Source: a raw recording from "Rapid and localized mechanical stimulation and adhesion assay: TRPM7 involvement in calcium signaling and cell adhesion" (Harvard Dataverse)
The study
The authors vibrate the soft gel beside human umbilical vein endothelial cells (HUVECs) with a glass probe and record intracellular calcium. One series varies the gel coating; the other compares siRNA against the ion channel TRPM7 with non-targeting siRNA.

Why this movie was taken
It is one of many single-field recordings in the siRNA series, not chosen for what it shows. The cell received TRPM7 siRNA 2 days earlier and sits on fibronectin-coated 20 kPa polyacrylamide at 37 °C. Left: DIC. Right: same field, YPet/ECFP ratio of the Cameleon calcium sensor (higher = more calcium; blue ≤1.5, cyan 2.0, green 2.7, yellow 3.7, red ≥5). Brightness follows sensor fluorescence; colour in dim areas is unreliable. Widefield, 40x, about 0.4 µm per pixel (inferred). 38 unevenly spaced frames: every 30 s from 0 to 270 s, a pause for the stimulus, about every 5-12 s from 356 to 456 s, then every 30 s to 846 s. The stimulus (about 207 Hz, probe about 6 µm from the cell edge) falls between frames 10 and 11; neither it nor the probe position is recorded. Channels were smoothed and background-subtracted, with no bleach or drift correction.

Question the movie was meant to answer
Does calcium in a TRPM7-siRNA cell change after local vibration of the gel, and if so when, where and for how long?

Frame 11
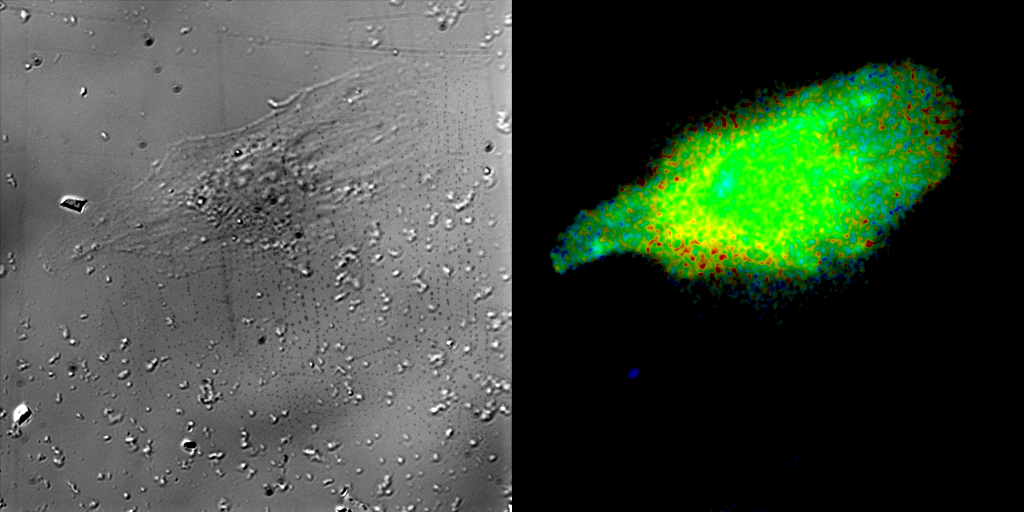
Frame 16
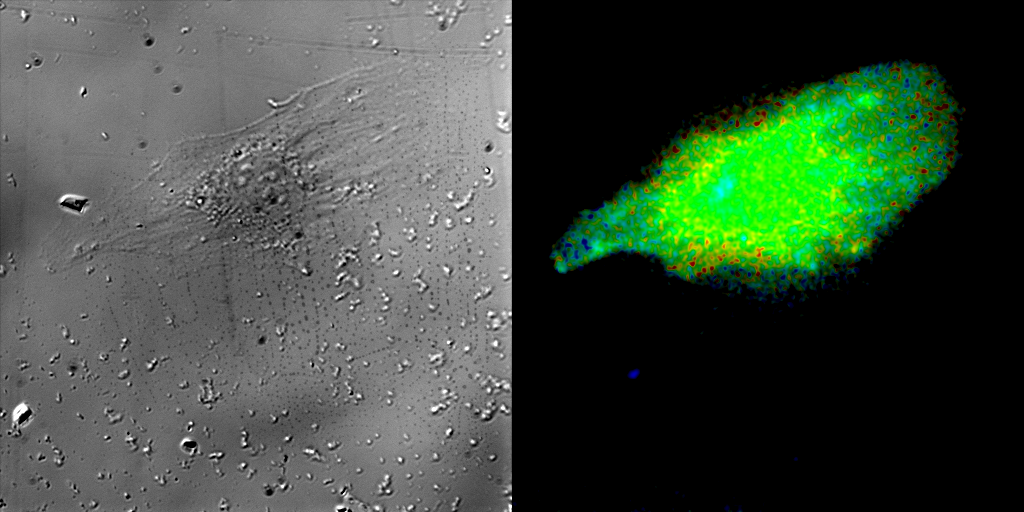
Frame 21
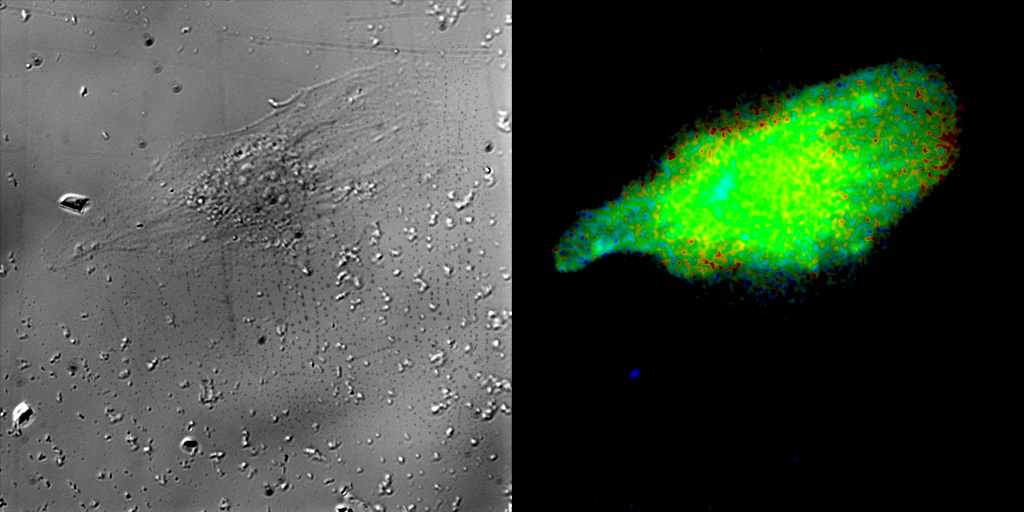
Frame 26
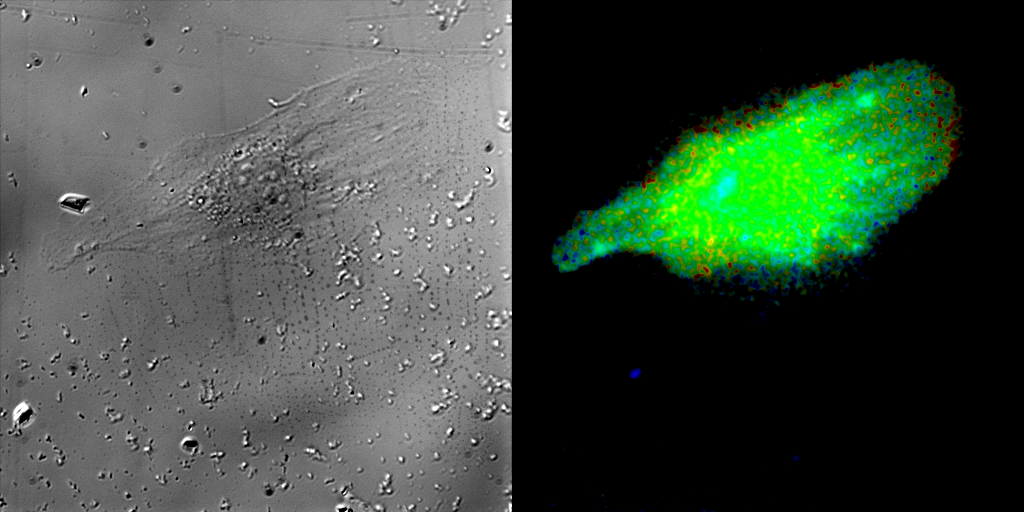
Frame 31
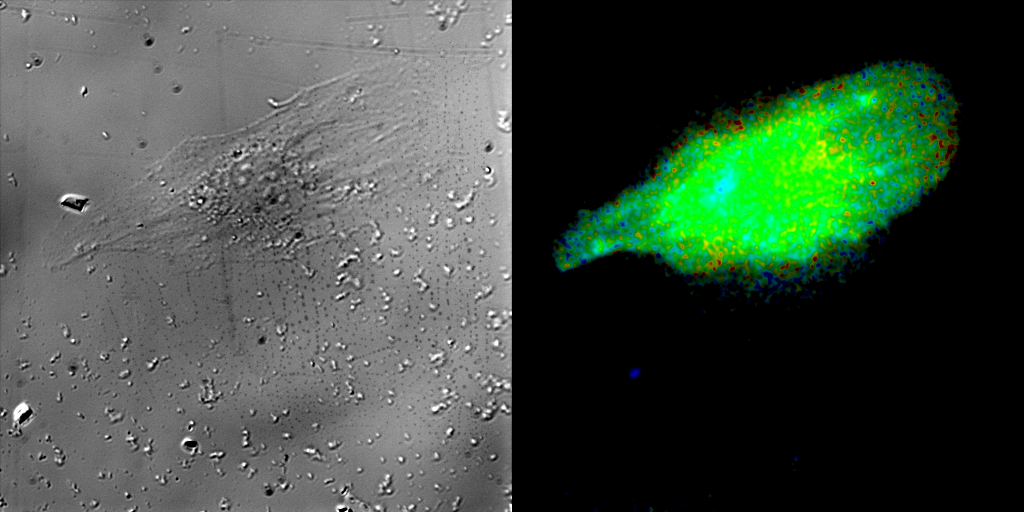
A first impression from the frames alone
Strong edge calcium event preceded by a flicker at the same site, delayed after vibration. Seen: a small margin patch flickers about 20-35 s before the event, fades and edges up in frame 22. It passes 4 in frame 23, spreads inward as a graded zone over nearly a fifth of the cell in frame 24, and has nearly gone in frame 25. It starts about 75 s after the first post-vibration image, away from the disturbed gel. If DIC and ratio panels are registered, its core lies beside a cluster of surface particles at the cell margin. Inference: a primed membrane or ER microdomain fires late, perhaps from IP3 build-up, slow stress transfer through actin, or local contact with particles; it may equally be spontaneous. The graded inward fade suggests a peripheral source with diffusion or failing relay, rather than a regenerative wave.

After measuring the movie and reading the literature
Cell edge flashes with calcium, later pulls back
In one blood-vessel cell, a stretch of edge well away from a vibrated spot showed a real, brief calcium rise about 75-80 seconds after imaging resumed, and part of that stretch later pulled back, but one event cannot show that the vibration caused the rise or that the two are linked.

What could not be tested comes first. There is no sham cell, no separate YPet and ECFP, no drug, and only one late event in one cell. The cause of the event, and any link to edge movement, are therefore open.

The event itself is real. The margin ratio was 2.7, 3.3, 4.4, 4.3 and 3.1 in frames 21-25. The zone reached 15% of the cell and faded inward. Brightness rose only 4-6%, which fits true calcium unless brightness is ECFP alone. Smoothing, clipping and compression could change its size, but hardly create a patch of hundreds of pixels that rises and recovers.

The claimed flicker fails: frame 19 is noise and frame 17 marginal. Frame 22 is the onset of the event.

The vibration is an uncertain trigger. Displaced particles lie below the cell, about 60 um from the event on an inferred scale, and the first rise after imaging resumed is elsewhere. One of the two strong margin transients in this cell came before the stimulus. None of five other movies has a comparably strong late margin event, but their later sampling is sparse, so this is weak. In favour of a delayed effect, the patch stayed mildly raised after stimulation. That elevation also coincides with dense imaging, so light exposure is a further rival. Spontaneous activity is the simplest reading, at about 65%.

The first reader did not mention what followed. Five contour points at the event margin withdrew 13-20 px, against a perimeter median of 1.5 px, and speed rose from about 0.7 to 3 px/min with a best break at 440 s, range 410-470 s. DIC shows the new edge leaving a particle cluster. A small part is the brightness threshold returning after the event.

Evidence against a link is substantial. Five of 14 hot contour points did not clearly retract. The flank was already moving. The margin of the pre-stimulus event hardly moved in the next two minutes. Perimeter tests give shift-p 0.075 and Spearman 0.04. Of four other movies with an early margin rise, two show more retraction there and two do not, including the one with the largest rise. I give a link about 40%.

Both ingredients are known. The nearest paper opened, a review, describes local calcium pulses driving MLCK-dependent retraction; another shows peripheral Piezo1 flickers evoked by the cell's own traction. What remains new is one example in a vibrated TRPM7-siRNA cell. The source scores a maximum near the probe and, in the passages read, does not report this.

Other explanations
Trigger:
1. Delayed effect of vibration (IP3, slow stress transfer), about 20-25%. For: timing, mild post-stimulus elevation at the patch. Against: about 60 um away, immediate rise elsewhere, a pre-stimulus event of the same form, 0 of 5 other movies. Needs sham cells; none available.
2. Dense light exposure, about 10%. For: event and mild cell-wide elevation fall within the densely imaged period, and the elevation ends in f26 when sampling slows. Against: f6 occurred at 30 s sampling. Needs dense imaging without stimulus; not available.
3. Particle contact, a possible contributor. For: cluster beside the core. Against: it was there from frame 1.
4. Primed site with a precursor: f19 is noise, f17 marginal; not supported.
Retraction: coincidence on an already retracting flank, about 60%; evidence as under the best explanation.
Processing artefact, <3% for the calcium event: smoothing (1.5 px), per-frame background subtraction, hue compression and clipping at 5 alter size and peak, but hardly one mid-brightness patch of hundreds of pixels that recovers; the residual local DIC shift f23-f26 was 0.0-0.4 px. For retraction, the brightness-threshold edge moved 1-2 px outward during the event as brightness rose, so some later inward movement is return; bleaching is uncorrected. DIC and the 1.5 px perimeter median exclude these as the whole cause.
Regenerative wave versus diffusion: undecided at 7 s sampling in widefield.

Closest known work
Nearest: PMC4421034 (review, opened, passages): local calcium pulses at the lamellipodium-lamella junction activate MLCK and drive retraction and adhesion; TRP channels including TRPM7 discussed. Same: a local edge pulse linked with retraction. Differs: small pulses at migrating fronts, no vibration. Left as new: only one example in a vibrated TRPM7-siRNA HUVEC, of larger extent (15% of the cell).
PMC6685976 (opened, passages): myosin-II traction evokes local Piezo1 flickers without applied force, more often at the periphery, inhibited by ML-7. Differs: flickers; no passage found for 'retract'.
PMC3203865 (opened, passages): same laboratory, HUVECs, gel vibration, local or global responses; no late remote margin event found in the passages read.
PMC4422584 (source, opened): near-probe transient; no late remote event found in the passages read.
PMC10706333 (review, opened, passages): puffs can be spontaneous; agonist waves run from periphery to centre; no edge retraction in the passages read.

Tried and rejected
Precursor flicker: f19 noise, f17 marginal. f24 calcium against later retraction round the perimeter: Spearman 0.04; Pearson 0.51, shift-p 0.075. Total retraction against largest transient: r 0.72, shift-p 0.075. Same comparison in five other movies: 2 positive at p 0.04-0.05 (uncorrected for five tests), 2 negative, 1 without a clear rise (D1-C2, max 0.13, r -0.03). Retraction timing in D2-C3 and NONTARG D1-C8: traces jump by tens of px, unusable. Displaced-particle threshold map contaminated by scattered pixels. First local-shift script failed, rerun in a check. Separate YPet and ECFP, sham comparison and drug tests could not be run.

